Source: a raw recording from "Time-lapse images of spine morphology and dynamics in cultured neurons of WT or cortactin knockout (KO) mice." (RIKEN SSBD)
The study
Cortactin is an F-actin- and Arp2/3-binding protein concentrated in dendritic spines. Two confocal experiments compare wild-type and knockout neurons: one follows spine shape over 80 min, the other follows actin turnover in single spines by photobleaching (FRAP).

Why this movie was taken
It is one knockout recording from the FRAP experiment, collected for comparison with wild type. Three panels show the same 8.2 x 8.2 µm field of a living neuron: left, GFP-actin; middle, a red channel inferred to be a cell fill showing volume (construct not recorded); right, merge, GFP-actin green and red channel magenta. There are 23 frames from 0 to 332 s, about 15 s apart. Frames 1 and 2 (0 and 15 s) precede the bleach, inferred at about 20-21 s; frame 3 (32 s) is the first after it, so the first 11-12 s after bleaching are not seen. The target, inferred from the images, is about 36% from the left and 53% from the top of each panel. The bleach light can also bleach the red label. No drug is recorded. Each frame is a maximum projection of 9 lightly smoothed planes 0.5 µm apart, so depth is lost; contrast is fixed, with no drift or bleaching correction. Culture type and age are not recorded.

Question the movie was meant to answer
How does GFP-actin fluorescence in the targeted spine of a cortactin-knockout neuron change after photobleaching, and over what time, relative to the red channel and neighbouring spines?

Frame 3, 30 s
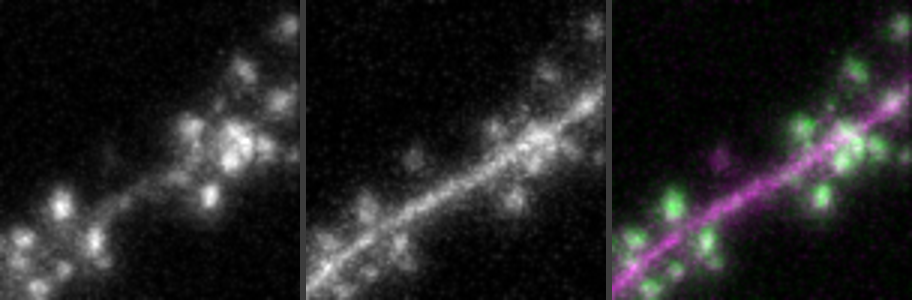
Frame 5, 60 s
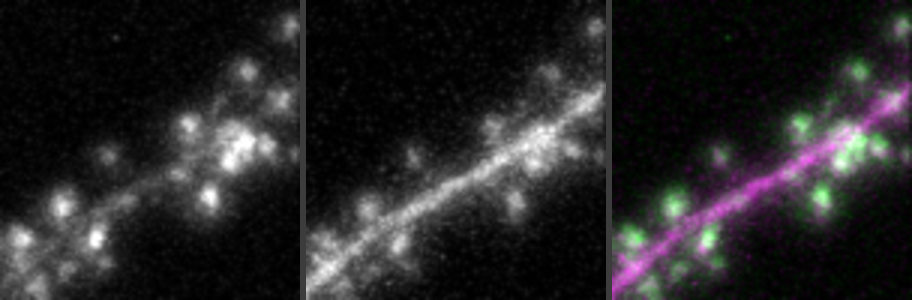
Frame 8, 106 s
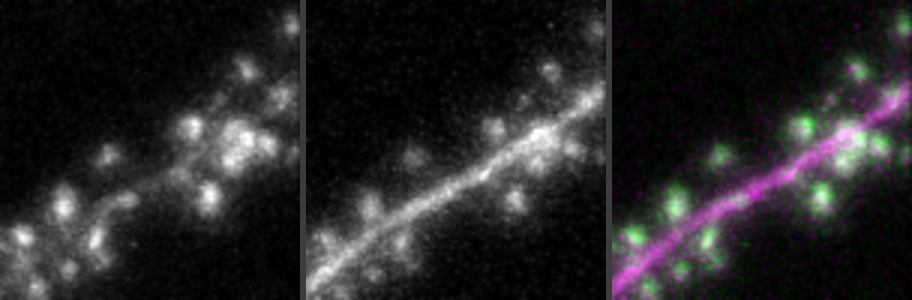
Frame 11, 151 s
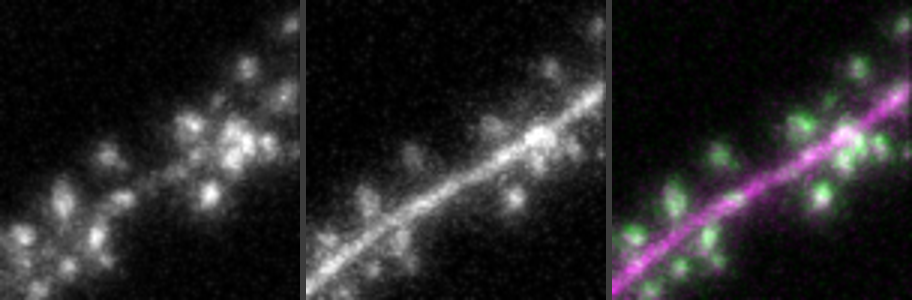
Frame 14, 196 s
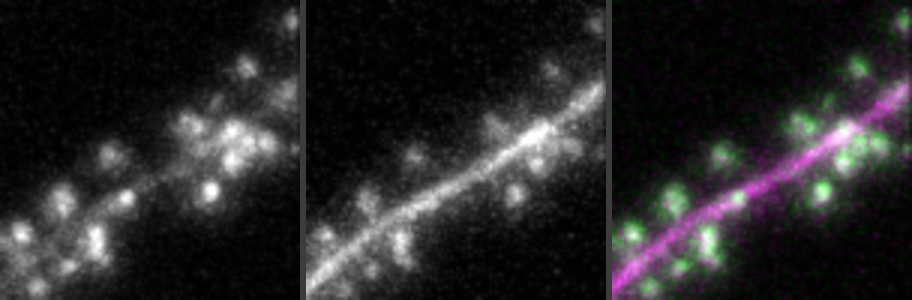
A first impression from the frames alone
A partly bleached actin spot on the shaft recovers, overshoots its starting level, then fades and edges off the axis. Seen: the spot nearly disappears at 30 s, returns by about 90-106 s, and becomes a compact focus brighter than the target at 166-196 s. Earlier measurement put it about a third above its pre-bleach peak with hardly any rise in the fill. It then dims and sits slightly off the shaft axis in several images from 257 s. Exchange alone should bring it back only to its earlier level, so the overshoot implies net actin concentration or a shape or depth change. Inference: a short spine overlying the shaft, a nascent protrusion, or a transient shaft actin patch. The bleach light may have provoked it.

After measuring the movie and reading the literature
Actin spot on dendrite temporarily brightens after bleaching
A small actin spot on a nerve-cell branch, half-bleached by stray light when a nearby spine was targeted, refilled and for about a minute held roughly a third more labelled actin signal than before; 2 of 21 other spots in two movies rose as much, so chance fluctuation, a change in shape or tilt, and an effect of the light all remain possible.

Three tests this finding needs cannot be run: individual z planes, a mock bleach, and a synaptic or membrane marker. The cause of the overshoot is therefore untested, and the claim concerns one spot in one knockout movie.

Dendrites carry actin patches on the shaft, at spine bases or shaft synapses, that exchange actin about as fast as spines (PMC6669925). This spot could be one, or a short spine seen over the shaft.

What is seen: the spot existed before the bleach. Afterwards it held 0.52 of its signal, against 0.16 in the target 1.2 µm away, and the shaft around it fell to 0.54-0.67, so stray bleach light very probably reached this stretch. It recovered by about 92-107 s, averaged 1.37 times its start at 167-212 s, then fell to 0.78 of that peak. A wide circle rises 1.31-1.34, so compaction is not enough; fill rose 12-15%, leaving green over red at 1.23. A late shift of about 0.1 µm is roughly one native pixel.

Exchange alone cannot exceed the starting level, so net gain or altered geometry is needed. The projection matters here: a maximum over nine planes keeps only the brightest plane, so tilt or depth change could produce some or all of the swing without actin being added. Smoothing and fixed contrast could not.

Is it tied to the bleach? Of 21 other non-target spots in two movies, 2 rise at least as much (1 of 14 knockout, 1 of 7 wild type); in the wider circle 5 of 21 do. So the first reader's refutation is partly met. But measurements also go against chance fluctuation. In the same field 0 of 14 match the spot's background-subtracted rise (1.47) or green/red rise, and 0 of 21 rise and then fall as it does. Among clearly bleached objects, 2 of 3 overshoot to this level, versus 2 of 21 others; this is post hoc and weak. Against a light effect, the knockout target, bleached far more, reached only 1.12.

The adjacent shaft stayed near 0.75 of its starting actin while its fill was mostly near normal. Slow exchange, movement into the spot, or geometry could each explain it.

The nearest paper opened, PMC4122166, reports overshoot and strong fluctuation in directly bleached spines and proposes light-induced severing. Only the half-bleached shaft location is new. Fly dendrites show moving shaft foci (PMC6168249). The source paper was not found.

Verdict (inference): stray bleaching, recovery, then a spontaneous fluctuation, about 50%; geometry about 22%; bleach-provoked assembly about 20%. Nothing here bears on cortactin.

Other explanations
1. Tilt, depth or shape change of an overlying short spine: about 0.22. For: 0.1 µm late offset, 12-15% fill rise, changing shape, whole-field brightening. A maximum projection reports the brightest plane, so a structure turning or stacking differently in z could brighten or dim without net actin change. Against: wide-circle signal rises nearly as much, and fill rises less than actin. Not testable without z planes.
2. Bleach light provoked net assembly: about 0.20. For: published for bleached spines; of the three clearly bleached objects (this spot and two targets, frame 3 at or below 0.52) 2 of 3 reach at least 1.37 x, versus 2 of 21 others (post-hoc, exact one-sided p about 0.06, my arithmetic). Against: the more strongly bleached knockout target reaches only 1.12; a 0.72-bleached wild-type shaft focus reaches 1.01; equal rises occur in unbleached spots. Needs a mock bleach, which does not exist here.
3. Nascent spine or filopodium: about 0.03. No protrusion is resolved.
Movement of actin from adjacent shaft into the spot could accompany any of these: segment stays near 0.75 while spot plus segment is 0.91-1.13 of pre. But the deficit starts at the bleach, so slow filament exchange explains it too. Remaining about 0.05: other.
Noise, saturation or in-plane drift alone is rejected.

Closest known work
PMC4122166 (opened), the nearest: GFP-actin FRAP in rat hippocampal spines. Same: signal overshoots pre-bleach and fluctuates strongly (17 ± 8.1% around the mean, SD 31% after 100 s), attributed to intrinsic or bleaching-induced fluctuation or enlargement, with severing and new barbed ends proposed. Differs: directly bleached spine heads; neighbouring spines unchanged in size on average. Left as new: the location only, a shaft spot half-bleached by stray light, n = 1.
PMC6669925 (opened): dendritic shaft F-actin patches with spine-like FRAP, position-stable for 60 min, cortactin-positive. Passages read describe no transient overshoot and no knockout.
PMC6168249 (opened): moving F-actin blobs in fly dendrites stall before branching. Same: transient shaft foci over minutes. Differs: organism, movement, branching.
PMC8303107 (opened in passages): cortactin-knockout spine FRAP, basal dynamics unaltered. Differs: spines only.

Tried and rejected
Noise: pre-bleach frames differ by 10%, yet three frames exceed the brighter by about 36%. Saturation at most 0.22%. Drift up to about 4 px, corrected. Compaction only: wide circle still 1.31-1.34 x. Global brightening: 5-8% over the field. Resolved protrusion: none. My earlier claim that such swings are simply ordinary: withdrawn after a check, because 0 of 14 in the same field match its background-subtracted or green/red rise and 0 of 21 show its rise and fall. Starting the baseline at any frame gives 3 of 21 others reaching 1.37. Not possible: individual z planes, mock bleach, synaptic marker, genotype comparison (one movie each).

